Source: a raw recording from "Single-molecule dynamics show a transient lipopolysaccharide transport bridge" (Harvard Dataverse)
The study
The authors dye-label one subunit at a time (LptA, B, C, D or E) of the machine that carries LPS from the inner to the outer membrane, and film single molecules in bacteria (inferred to be live Escherichia coli) by TIRF, which lights only the cell side next to the coverslip.

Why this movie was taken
It is one of several recordings of labelled LptB, the cytoplasmic ATPase of the inner-membrane complex, collected for tracking with and without arabinose induction of LptC(G153R), a mutant with disrupted binding to LptA. This is an uninduced control (no arabinose); no stimulus is given. Yellow to white: LptB (the file name suggests a JF dye; tag unknown). Blue: cell bodies from one inverted phase-contrast still taken about 19 s earlier and repeated in every frame, so it cannot show change and may be offset. Single panel, 30.7 µm wide, 0.080 µm per pixel; 150 frames, 0.10 s apart, 0 to 15.2 s, the start of a 51 s recording. Spot-rich crop, lightly smoothed, static background subtracted, fixed contrast; no bleach or drift correction. Spots may vanish by bleaching, blinking or leaving the lit zone; some may be dye on the glass. Brightness and spot counts are not comparable between movies.

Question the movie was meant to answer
How do individual LptB spots behave over time in uninduced cells, as a baseline for cells induced to make LptC(G153R)?

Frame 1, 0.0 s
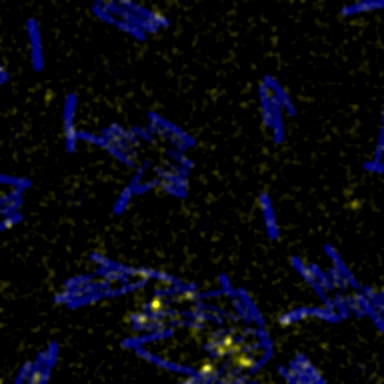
LptB is the cytoplasmic ATPase of the inner-membrane LPS extractor. In the known machine, a pair of LptB subunits binds LptF and LptG; ATP binding closes the pair and is thought to squeeze LPS toward LptC, and hydrolysis resets the pump (PMC6744409). LPS then passes along an LptA bridge to LptD/E in the outer membrane. LptB is therefore a cytoplasmic handle on the whole complex. An unbridged complex should diffuse within the inner membrane, whereas one coupled through LptA to the outer membrane, where proteins hardly move (PMC11912417), should be held nearly still. LptC(G153R) weakens the LptC–LptA joint; without arabinose, these cells should mostly keep normal LptC and be able to form bridges.

At the start, detectable LptB is sparse. A few bright spots and several dimmer ones lie mainly in the large crowded cell group, another sits near the tip of a neighbouring cell, and many cells show none. That probably reflects sparse labelling and the thin lit zone rather than cells lacking this essential ATPase. The brightest spots could carry two dyes, since LptB works as a dimer, or be overlapping complexes. The hazier patch beside them could be several neighbours or molecules moving during the exposure. Faint signal between cells is probably background or dye on glass. One frame cannot separate tethered from diffusing LptB. Persistence in place will help but not settle it, because an inner-membrane protein such as TonB is also confined, to about 0.27 µm in radius (PMC5147803).

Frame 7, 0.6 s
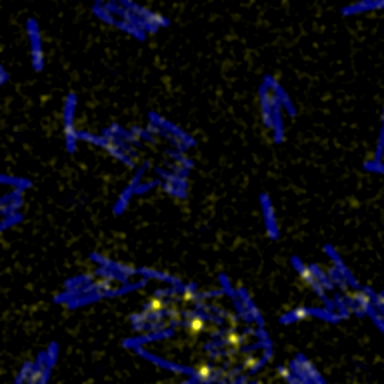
Within this first half second, LptB already shows two behaviours: some molecules stay put and others are seen only briefly. The bright spot in the upper left of the crowded group holds its position in every frame, as a complex coupled through LptA to the outer membrane would, although LptB on glass would look the same. Two spots lower in that group stay within a few hundred nanometres, so they are confined rather than roaming, or wobble through localisation error and crowded neighbours.

A new spot near the middle of the group appears at about 0.2 s and brightens almost in place to 0.6 s. That probably reflects entry into the lit zone, dye recovery or a second labelled LptB, not proof of bridge assembly. In the neighbouring cell, LptB at the tip fades by 0.3 s, and a spot appears about 1.3 µm along the cell by 0.5 s. One membrane complex would rarely travel that fast, so this is more likely a second molecule, or LptB not bound to LptFG.

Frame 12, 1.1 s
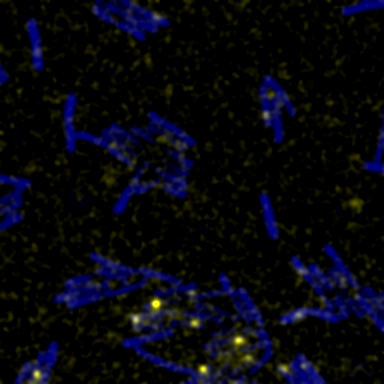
LptB keeps its mixed behaviour, and one molecule now looks more mobile than its neighbours. The upper-left LptB in the crowded group has held the same spot for the full 1.1 s, which fits either a bridged complex or dye on glass, and the lowest one has moved only about 0.2 µm. The lower-right LptB dims at 0.8–0.9 s and is bright again by 1.0 s, ending about 0.45 µm from its 0.6 s position. If it is one molecule, that suggests slow membrane diffusion, as for an unbridged complex, but a neighbour taking over would look similar.

The central LptB stays bright until 0.9 s, then drops over two frames to a weak remnant without travelling. Loss of one of two dyes, perhaps on an LptB pair, would explain this, as would blinking or overlapping complexes; bridge release would not by itself dim it. The spot above it flickers in place, probably blinking. Elsewhere LptB appears for only a frame or two, including in an isolated cell at 0.8–0.9 s, too briefly to assign a state.

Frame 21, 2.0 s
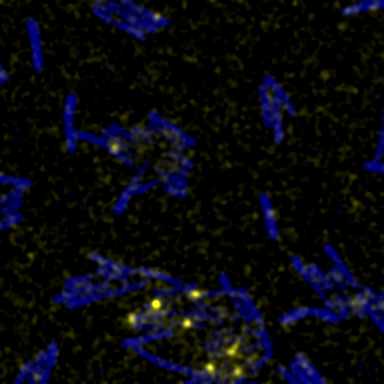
LptB is now both held and on the move. The upper-left LptB of the crowded group has stayed put for 2.0 s, and LptB near the end of a cell in the top group holds its place too. In the lower-left cell, LptB keeps within about 0.4 µm for 0.8 s. This fits complexes coupled to the outer membrane, though dye stuck beneath a cell would look the same. In the group at the right, by contrast, LptB travels about 0.6 µm toward the cell tip from 1.4 to 1.8 s, lit in every frame, then is gone by 1.9 s: slow inner-membrane diffusion, as an unbridged complex would show, followed by bleaching, blinking or escape from the lit zone. The lower-left spot fades where it sits, so it probably bleached or blinked.

Other LptB signals in the crowded group are intermittent. The lowest, which I had counted as confined, is lost at 1.5–1.8 s, then a spot returns 0.4–0.6 µm away. The central remnant also disappears, and a spot appears at 2.0 s about 0.6 µm away. Either could be slow membrane diffusion with blinking, or a different molecule. At lower right, a second LptB appears at 1.5 s about 1.3 µm from the first, and by 1.8 s their signals blur together. Just below them, two further LptB sites about 1 µm apart are lit together at 1.4–1.6 s, so labelled molecules here sit close enough for identities to be confused.

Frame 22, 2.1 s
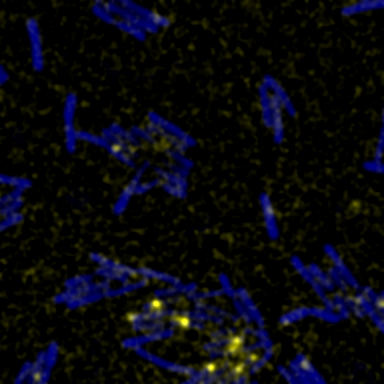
LptB changes mainly through single-frame appearance and loss, while a few molecules stay anchored. The upper-left complex of the crowded group remains fixed at 2.1 s, and LptB in the group above it shifts only about 0.1 µm, within localisation error. The spot at the group's upper edge vanishes in one frame, as expected for blinking or bleaching of a dye rather than a complex drifting away.

The central LptB brightens and shifts roughly 0.25 µm, gaining a faint shoulder. A short membrane step is possible, but a second labelled molecule nearby could pull the peak the same way. At lower right, the brightest point moves about 0.9 µm along an elongated signal already present at 2.0 s, so two neighbours probably traded brightness.

In the lower-left cell, LptB is a little brighter again near its earlier position, favouring blinking over the bleaching I suggested, although noise could contribute.

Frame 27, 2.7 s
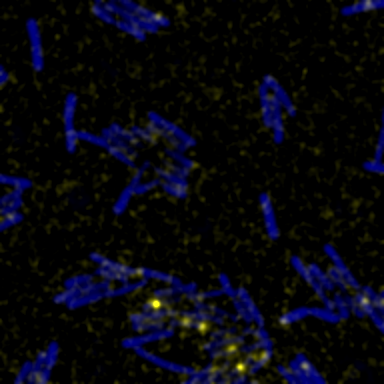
LptB's commonest change in the crowded group is dimming and recovery near the same sites, which fits dye blinking on complexes that stay nearby, although a molecule moving too fast to focus for a frame would dim in the same way. The left-edge LptB is lost at 2.2–2.3 s, returns within about 0.2 µm at 2.4–2.6 s, and is gone again at 2.7 s. One lower LptB skips 2.3 s and reappears in place. The upper-left LptB never moves.

The central LptB fades by 2.3 s and recovers near its 2.1 s position, while a second spot about 1.4 µm away becomes clear at 2.4 s. Both are present through 2.7 s, so at least two labelled molecules sit here, and a jump between them is not needed.

At lower right, the elongated signal resolves into two spots about 0.9 µm apart at 2.2 s, supporting neighbours trading brightness. Returning in place fits outer-membrane coupling, but dye on glass could do the same, and one-frame signals, as in an isolated cell at 2.2 s, remain unassignable.

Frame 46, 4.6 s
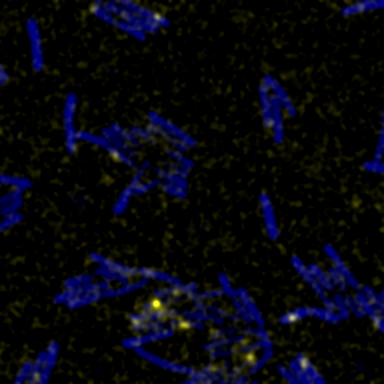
LptB now shows movement within the membrane beside complexes that stay put. The left central LptB, which I read as blinking at a fixed site, is sharp at 2.9–3.0 s, spreads into haze from 3.1 to 3.7 s, sharpens at 3.8–4.0 s about 1 µm away, and a sharp spot is back near the first site at 4.4 s. Roughly three quarters of the light in this area persists during the haze, so LptB was probably moving during the exposures rather than dark, though two dim molecules could look similar. In the upper middle group, the left LptB shifts about 0.5 µm along its cell from 4.2 to 4.5 s, lit in every frame, which also suggests slow inner-membrane diffusion.

The lowest bright LptB in the crowded group is less clear. It stays within about 0.4 µm until 3.7 s, then a spot lies 0.6 µm farther toward the group's edge by 3.9 s and holds there, dark only at about 4.2–4.5 s. One short run by a single complex would explain this, but two neighbours here were lit together earlier at nearly these positions, so brightness passing between them is as likely. Its other neighbour holds within about 0.3 µm until 4.0 s and then fades, as a held complex with a bleaching or blinking dye would. The upper-left LptB has not moved in 4.6 s.

In two isolated cells, LptB shifts 0.5–0.9 µm along the cell before fading, probably by diffusion. The two sites about 3 µm apart in the upper middle group are lit together at 3.5–3.6 and 4.1–4.3 s, so they are separate molecules.

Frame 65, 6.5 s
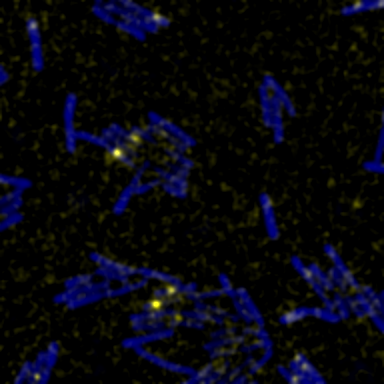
LptB mostly stays within a few hundred nanometres over these two seconds while its signals switch on and off. Coupling to the outer membrane would do this, but so would an inner-membrane complex in a small domain. The upper-left LptB remains fixed at 6.5 s. Its upper neighbour fades by 5.9 s, then reappears within about 0.3 µm. In the upper middle group, two sites are dark at 6.2 s and relit in place at 6.5 s. Such returns suggest blinking rather than arrival of roaming molecules, though dye on glass could also blink.

The central LptB is lit from 4.9 to 6.2 s, dimming at 5.6 s, and ranges over about 0.6 µm, so it is confined at most loosely, unlike the upper-left one. Its elongated signal at 5.5 s suggests movement or two close molecules; by 6.5 s only a weak spot remains nearby.

The lower LptB near the crowded group's edge stays bright to 4.8 s and fades by 5.0 s at the same place, so it was held at the end. In an isolated cell, LptB shifts about 0.6 µm toward the tip between 5.9 and 6.2 s, probably by diffusion. At the left edge, a 1.3 µm change in position more likely reflects a second molecule.

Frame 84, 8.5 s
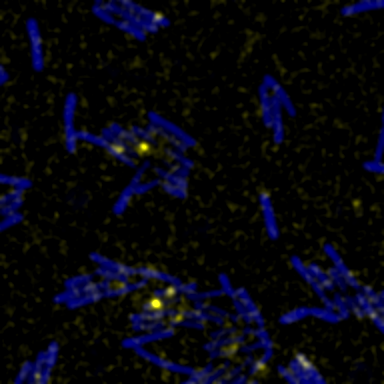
LptB mostly stays near its earlier positions here, and several signals go dark and relight near the same place, as blinking dyes on slowly moving or held complexes would. The upper-left LptB is still fixed at 8.5 s; so long a stay without movement or fading keeps dye on glass a real alternative. Its upper neighbour is dark from 6.6 to 7.3 s, returns by 7.5 s, then wanders within about 0.6 µm and back, so it looks confined rather than immobile.

In the upper middle group, the bright LptB dims in place by 7.1 s, flares again at 7.3 s, then shifts about 0.6 µm by 7.8 s before moving back by 8.5 s, suggesting a loosely held complex or two close molecules. About 2 µm away, another LptB flickers weakly at 7.8–8.4 s and flares at 8.5 s, probably a blinking dye that was already in place.

At lower right, two sites about 2.3 µm apart alternate, and both show at 8.5 s, so these are separate molecules. On the left, a 1.5 µm change between 7.1 and 7.5 s is fast for a membrane complex and more likely a second LptB.

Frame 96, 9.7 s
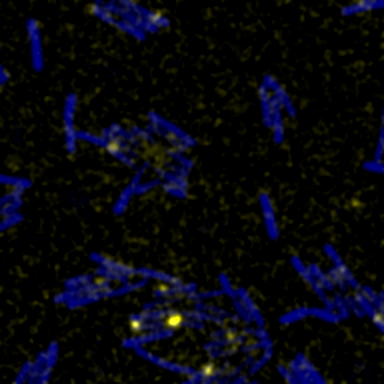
The longest-held LptB in this control now loses both its brightness and its stillness. The upper-left LptB of the crowded group, fixed to within about 0.03 µm until 8.6 s, falls to about a third of its light by 8.8–8.9 s, climbs back by 9.2–9.3 s, and is gone by 9.6 s. From 8.7 s its position scatters over about 0.6 µm. The steady molecule may have bleached, leaving the signal of a more mobile LptB nearby, or a held complex may have come loose before its dye went dark. Pure blinking at a fixed site, or a single dye stuck on glass, would not wander in this way, but the long dwell alone still does not prove outer-membrane coupling.

The central LptB, about 2 µm away, brightens strongly from 9.4 to 9.7 s. Both sites are lit at 9.4–9.5 s, so this is not the upper-left molecule moving. Its elongated, double-peaked signal suggests two close molecules, or movement during exposure. A left-edge LptB seen only at 9.7 s is probably another molecule.

In the upper middle group, the left LptB stays within about 0.7 µm throughout, whereas its neighbour blinks. At the crowded group's lower-right edge, LptB drifts about 0.5 µm between 8.5 and 9.1 s, consistent with slow membrane diffusion, then disappears; the one lit about 4 µm away at 9.5 s must be different.

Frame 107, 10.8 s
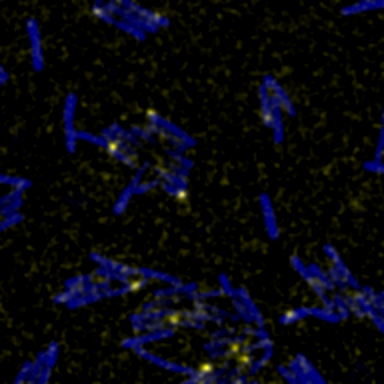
LptB mostly stays close to where it was, while its signals brighten, dim and relight. The left-edge LptB of the crowded group, new at 9.7 s, flares at 9.9–10.0 s, falls to about a fifth of that light by 10.6 s, relights near the same place at 10.7 s and is dark at 10.8 s, creeping 0.4–0.5 µm in all. That suggests a loosely confined complex whose swings in brightness come from dye blinking, possibly with two dyes on an LptB pair.

The central signal breaks up into haze by 10.1–10.4 s, with most of its light lost, then a spot returns at 10.8 s within about 0.2 µm of the 9.7 s peak. The lowest LptB likewise darkens at 10.1 s and relights nearby, favouring blinking over departure.

In the upper middle group, LptB lights at a cell tip at 9.9 s, steps about 0.4 µm, then stays within about 0.1 µm from 10.1 to 10.8 s. Outer-membrane tethering fits, as would trapping at the pole or dye on glass. Farther left, one LptB vanishes after 10.4 s and another appears about 3 µm away at 10.6 s, too far for one membrane complex.

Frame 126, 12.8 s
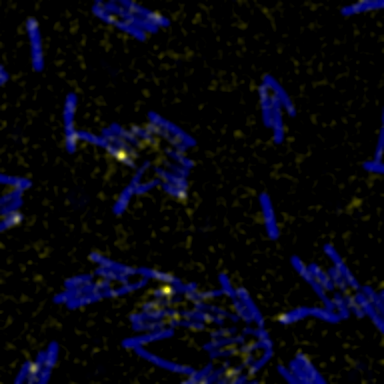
LptB remains mostly place-bound while its signals switch off and on, and the central site of the crowded group now supports this most clearly. It is dark by 11.1 s, flares at 11.8 s, weakens at 12.1 s and flares again at 12.3–12.4 s, with the two flares within about 0.1 µm. Light is lost from the whole neighbourhood in the gaps, so LptB did not simply blur by moving there; blinking on a confined complex explains that better than repeated arrivals, although dye on glass could do the same. A left-edge LptB about 3 µm away is equally bright at 12.4 s, so it is separate. The LptB lit at 12.6–12.8 s lies about 1.4 µm from the long-held upper-left site and matches the place of that site's upper neighbour, so the neighbour has probably relit while the long-held site stays dark, as bleaching would leave it.

In the upper middle group, the lower cell-tip LptB stays within about 0.4 µm throughout while dimming, consistent with tethering or trapping at the pole. The left LptB, after a dark spell, relights and shifts about 0.8 µm along its cell from 12.5 to 12.8 s, lit in each frame: slow membrane diffusion is possible, as is brightness passing to a second molecule.

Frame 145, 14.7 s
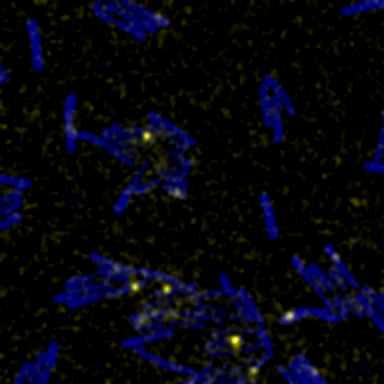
LptB shows movement and holding side by side. The clearest mover is a second LptB in the upper middle group, which drifts about 1 µm between 13.4 and 14.7 s while lit in every frame, as an inner-membrane complex without a firm LptA link might. The left LptB there also seems to slide back about 0.7 µm along its cell from 12.8 to 13.7 s, flare, and go dark by 14.1 s. At 12.9–13.0 s, however, two LptB molecules about 1.2 µm apart are lit in that same place, and the flare is elongated, so brightness passing from one to the other explains this as well as diffusion does. The left LptB, the drifting one and a third are all lit at 13.4 s, so they are separate molecules.

In the crowded group, the upper neighbour of the long-held site dims at 13.4–13.7 s and recovers within about 0.2 µm, which fits a blinking dye on a confined complex. The long-held upper-left site itself stays dark, so bleaching there remains the simplest reading. Another LptB 2.5–3 µm away, lit from 13.8 s, shifts about 0.6 µm. In the left-edge group, LptB jitters back and forth within about 0.7 µm near a cell end, so it is probably confined, and is dark by 14.7 s.

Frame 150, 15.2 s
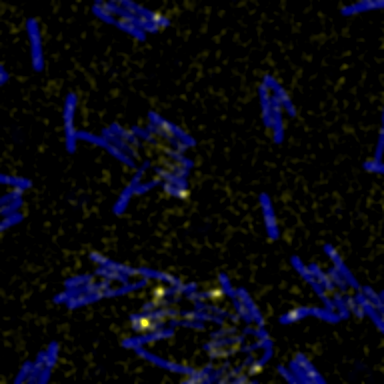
LptB ends this control stretch with signals that switch on and off near fixed places and a few short movements. At the crowded group's left edge, one LptB lights at 14.9 s and brightens to 15.2 s within about 0.2 µm. The lower-right LptB dims in place and is lost by 14.9 s. Both fit blinking, or bleaching for the loss, on held complexes, though glass-bound dye could do this too. A dim spot on bare glass outside any cell, steady and fixed until 14.8 s, goes out in a single frame, as one bleaching dye would, so some dye does sit on the glass here.

The upper neighbour of the crowded group's long-held site stays put to 14.9 s, is dark at 15.0 s and reappears about 0.5 µm away: a short membrane step or another molecule.

In the upper middle group, two LptB molecules about 1 µm apart are both lit at 14.9–15.0 s, then fade in turn. A second molecule so near adds some doubt to the 1 µm drift I described there, but that signal was lit throughout, so movement remains the better reading. The cell-tip LptB shifts about 0.5 µm in 0.2 s, then holds within about 0.1 µm, as if it moves between resting places at the pole, or as if two molecules sit there.

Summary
LptB is the cytoplasmic ATPase that powers LPS extraction by LptFG. In the known machine, LPS then passes through LptC and an LptA bridge to LptD/E, so a bridged LptB should hold still and an unbridged one should diffuse in the inner membrane. Here, most LptB that could be followed stayed within a few hundred nanometres while its signal switched on and off, but few molecules were truly still. The upper-left LptB of the crowded group stayed fixed to within about 0.03 µm until 8.6 s, then dimmed, recovered while scattering over about 0.6 µm, and was dark from 9.6 s to the end; a spot that lit later about 1.4 µm away was its upper neighbour. LptB near a cell end in the top group held within about 0.05 µm throughout. The lowest site was lit at 0.0, 2.0 and 10.8 s within about 0.3 µm, with dark spells between. A cell-tip LptB in the upper middle group, first lit at 9.9 s, ranged over about 0.5 µm, with a dark spell at 13.2–14.0 s. Movement is clearest in two unbroken sequences: 0.6 µm toward a cell tip at 1.4–1.8 s and about 1 µm at 13.4–14.7 s. The apparent shifts at 2.7–4.6 s and 12.8–13.7 s may be neighbours trading brightness.

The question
Partly. In uninduced cells, LptB is mixed: a few spots are immobile, most that can be followed for 0.6 s or longer spread by roughly 0.1–0.25 µm about their mean and wander farther with time, and many are too brief to classify. The spread of the wandering ones grows as expected for slow membrane diffusion, roughly 0.06 µm²/s, though crowding and short tracks make this rough. The immobile few fit coupling to the outer membrane, but dye on glass, which is present, would also stay still. Confinement over a few hundred nanometres does not by itself report a bridge: TonB, in the inner membrane, is confined on a similar scale (PMC5147803), and two further uninduced and two induced recordings measured the same way gave a similar typical spread (0.15–0.19 µm). This movie shows no induced cells, so the effect of LptC(G153R) cannot be judged from it. Fast, unbound LptB would blur out in a 0.1 s exposure, so spots over-represent slow molecules.

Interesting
1. LptB near a cell end in the top group was detected in almost every frame and hardly moved, while the upper middle cell tip was lit on and off from 9.9 s. Polar trapping or long-lived bridges could explain this. Low confidence; the dim spot on bare glass was just as steady, so dye on glass or residual background could too. Map positions along many cells, with unlabelled and dye-only controls.

2. The upper-left LptB lost its stillness when it lost brightness at 8.7–9.5 s. This could be a bridge letting go before the dye failed, or a steady molecule bleaching beside a mobile one. Low confidence. Look for the same order of events at many isolated spots, with LptA depletion and fixed cells for comparison.

3. Central LptB flared strongly at 9.4–9.7, 11.8–12.0 and 12.3–12.4 s, the last two within about 0.1 µm, yet at 3.1–3.7 s LptB there blurred with most of its light kept. Blinking and movement may both be at work, on an LptB pair or adjacent complexes. Low to moderate confidence. Use shorter exposures and sparser labelling, counting bleaching steps.

